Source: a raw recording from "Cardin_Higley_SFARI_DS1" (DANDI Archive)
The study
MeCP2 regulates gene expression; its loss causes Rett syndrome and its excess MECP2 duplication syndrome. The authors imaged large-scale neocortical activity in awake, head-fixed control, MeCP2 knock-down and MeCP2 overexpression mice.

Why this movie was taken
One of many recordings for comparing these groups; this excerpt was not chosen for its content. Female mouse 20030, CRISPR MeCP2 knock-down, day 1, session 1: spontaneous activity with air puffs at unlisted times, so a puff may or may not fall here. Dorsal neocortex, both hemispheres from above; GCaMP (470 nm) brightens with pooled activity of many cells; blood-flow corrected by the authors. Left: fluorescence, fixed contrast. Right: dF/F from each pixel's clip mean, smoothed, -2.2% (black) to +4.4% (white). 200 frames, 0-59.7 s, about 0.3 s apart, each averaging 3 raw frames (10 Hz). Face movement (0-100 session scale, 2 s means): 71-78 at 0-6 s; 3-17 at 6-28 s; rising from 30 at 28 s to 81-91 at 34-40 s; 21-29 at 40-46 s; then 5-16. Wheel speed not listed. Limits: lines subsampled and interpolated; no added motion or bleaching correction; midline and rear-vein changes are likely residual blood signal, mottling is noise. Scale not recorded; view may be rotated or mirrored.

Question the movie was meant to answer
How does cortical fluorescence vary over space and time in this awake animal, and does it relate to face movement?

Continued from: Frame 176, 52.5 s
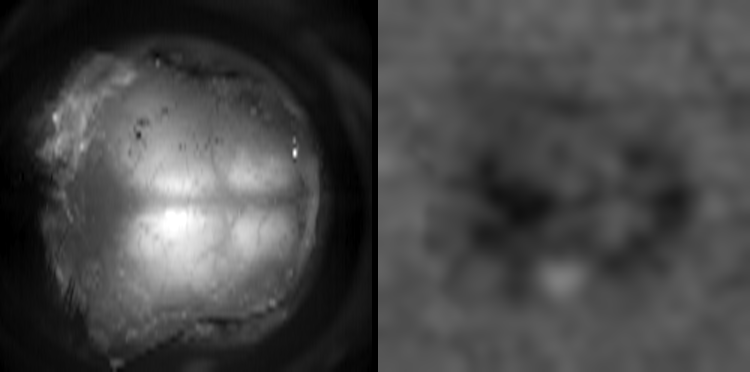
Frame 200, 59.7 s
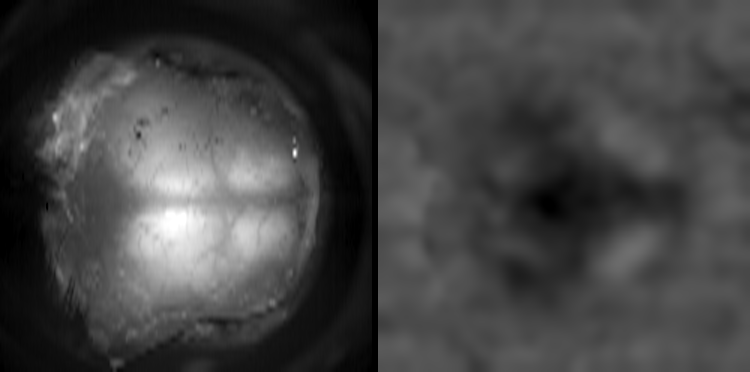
The cortex passes through its deepest low state of the clip, partly recovers, dips again behind and ends with weak frontal bands, all while the face stays quiet (5-7). The mid-lateral focus is gone by 52.8 s; at 53.7 s a smaller, weaker one flickers further forward in the same hemisphere, probably a neighbouring patch firing. Medial and frontal cortex of both hemispheres are low from 53.1 s, and at 56.1 s medial cortex falls beyond the -2.2% display floor. It stays nearly as low to 57.0 s, then about half of the depth is lost in one 0.3 s step. So abrupt a return fits shared firing resuming after a pause, although the core follows the sinus, so residual blood signal probably deepens it.

Posterior-medial cortex and the midline sink again by 59.1-59.4 s while frontal cortex recovers. At 59.7 s paired frontal bands, probably motor cortex, stand just above average beside a still-low midline, resembling 16.5 s and, more weakly, 44.1 s. In this animal, mean cortical activity follows facial movement closely from one 2 s period to the next, but quiet periods contain several different regional patterns, so movement predicts the overall level better than its distribution.

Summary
Sensory, motor and association areas of the two hemispheres share callosal, thalamic and neuromodulatory input, so their pooled calcium often changes together. The cortex began active, with a posterior burst at 3.0 s and a wider activation at 5.1 s, then fell from 5.4 s into a medial trough by 6.6 s. During quiet it fluctuated: posterior-medial troughs (7.8, 10.8, 14.1 s), brief anterior-lateral pulses (11.7, 15.6, 16.5, 28.5 s) and a frontal trough (20.4-22.8 s) that spread briefly at 21.9 s. A posterior-medial burst at 29.4 s mostly faded within about 0.9 s, before a broad bilateral activation peaked near 31.5 s and continued as a fluctuating plateau, with further posterior bursts at 35.1 and 37.8 s, until about 38.4 s. Medial cortex then fell by 41.1 s and recovered by 43.5 s. Frontal bands rose briefly at 44.1 s, followed by waxing and waning low activity, deepest at 56.1 s, and weak frontal bands at 59.7 s. These changes probably reflect shared excitatory drive and arousal, with residual blood signal strongest along the midline.

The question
Largely answered for the overall level, partly for the pattern. Fluorescence varies mostly bilaterally, over a few tenths of a second to several seconds, and differs between medial-posterior, frontal and lateral cortex. Averaged over the same 2 s periods, mean cortical signal follows face movement closely (r about 0.9 in this clip, about +1.6% when face scores exceed 60 and -0.7% when they are below 25), though this rests on only two active episodes. In other mice, wide-field voltage signals also rise with arousal without delay [PMC11209646]. Below that scale the link loosens: cortex eased at 37.2 s and reached average at 38.7-39.0 s while face scores were 81-91, and quiet periods held both frontal elevation (16.5, 28.5 s) and frontal dimming (21.6 s). The 2 s face averages, unlisted puffs and missing wheel speed prevent ordering or causal claims. One knock-down animal says nothing about the effect of MeCP2; one control recording of the dataset also shows a strong link (r about 0.8).

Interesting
1. Frontal bands rise for well under a second or so while medial cortex is average or low (15.6, 16.5, 28.5, 44.1 s), and fall as posterior cortex dims at 45.0 s. Frontal and posterior-medial networks may be driven partly independently. The pattern is moderately certain, its cause not. Test with regional correlations across all sessions, and with a calcium-insensitive reference channel.

2. Much the same lobed posterior pattern recurs at 3.0, 29.4, 35.1 and 37.8 s (map correlation about 0.9), and at 29.4 s it precedes the broad, persistent activation by about 2 s. It could be a sensory or movement-onset volley of one network; confidence in the recurrence is moderate, in its cause low. Align many events to puff times, wheel speed and pupil size, and image acetylcholine or noradrenaline sensors.

3. A small mid-lateral site in one hemisphere brightens alone at 19.5 and 52.2-52.5 s, during facial quiet. Local somatosensory firing is a likely cause; confidence is low from two events. Compare with paw and whisker video, and map limb touch responses.

4. The 41.1 s trough falls over about 0.6 s but recovers over about 2 s. It may be a shared pause followed by staggered return of drive; confidence is low to moderate, because blood signal could slow recovery. Combine imaging with electrode recordings, and compare troughs with control mice.

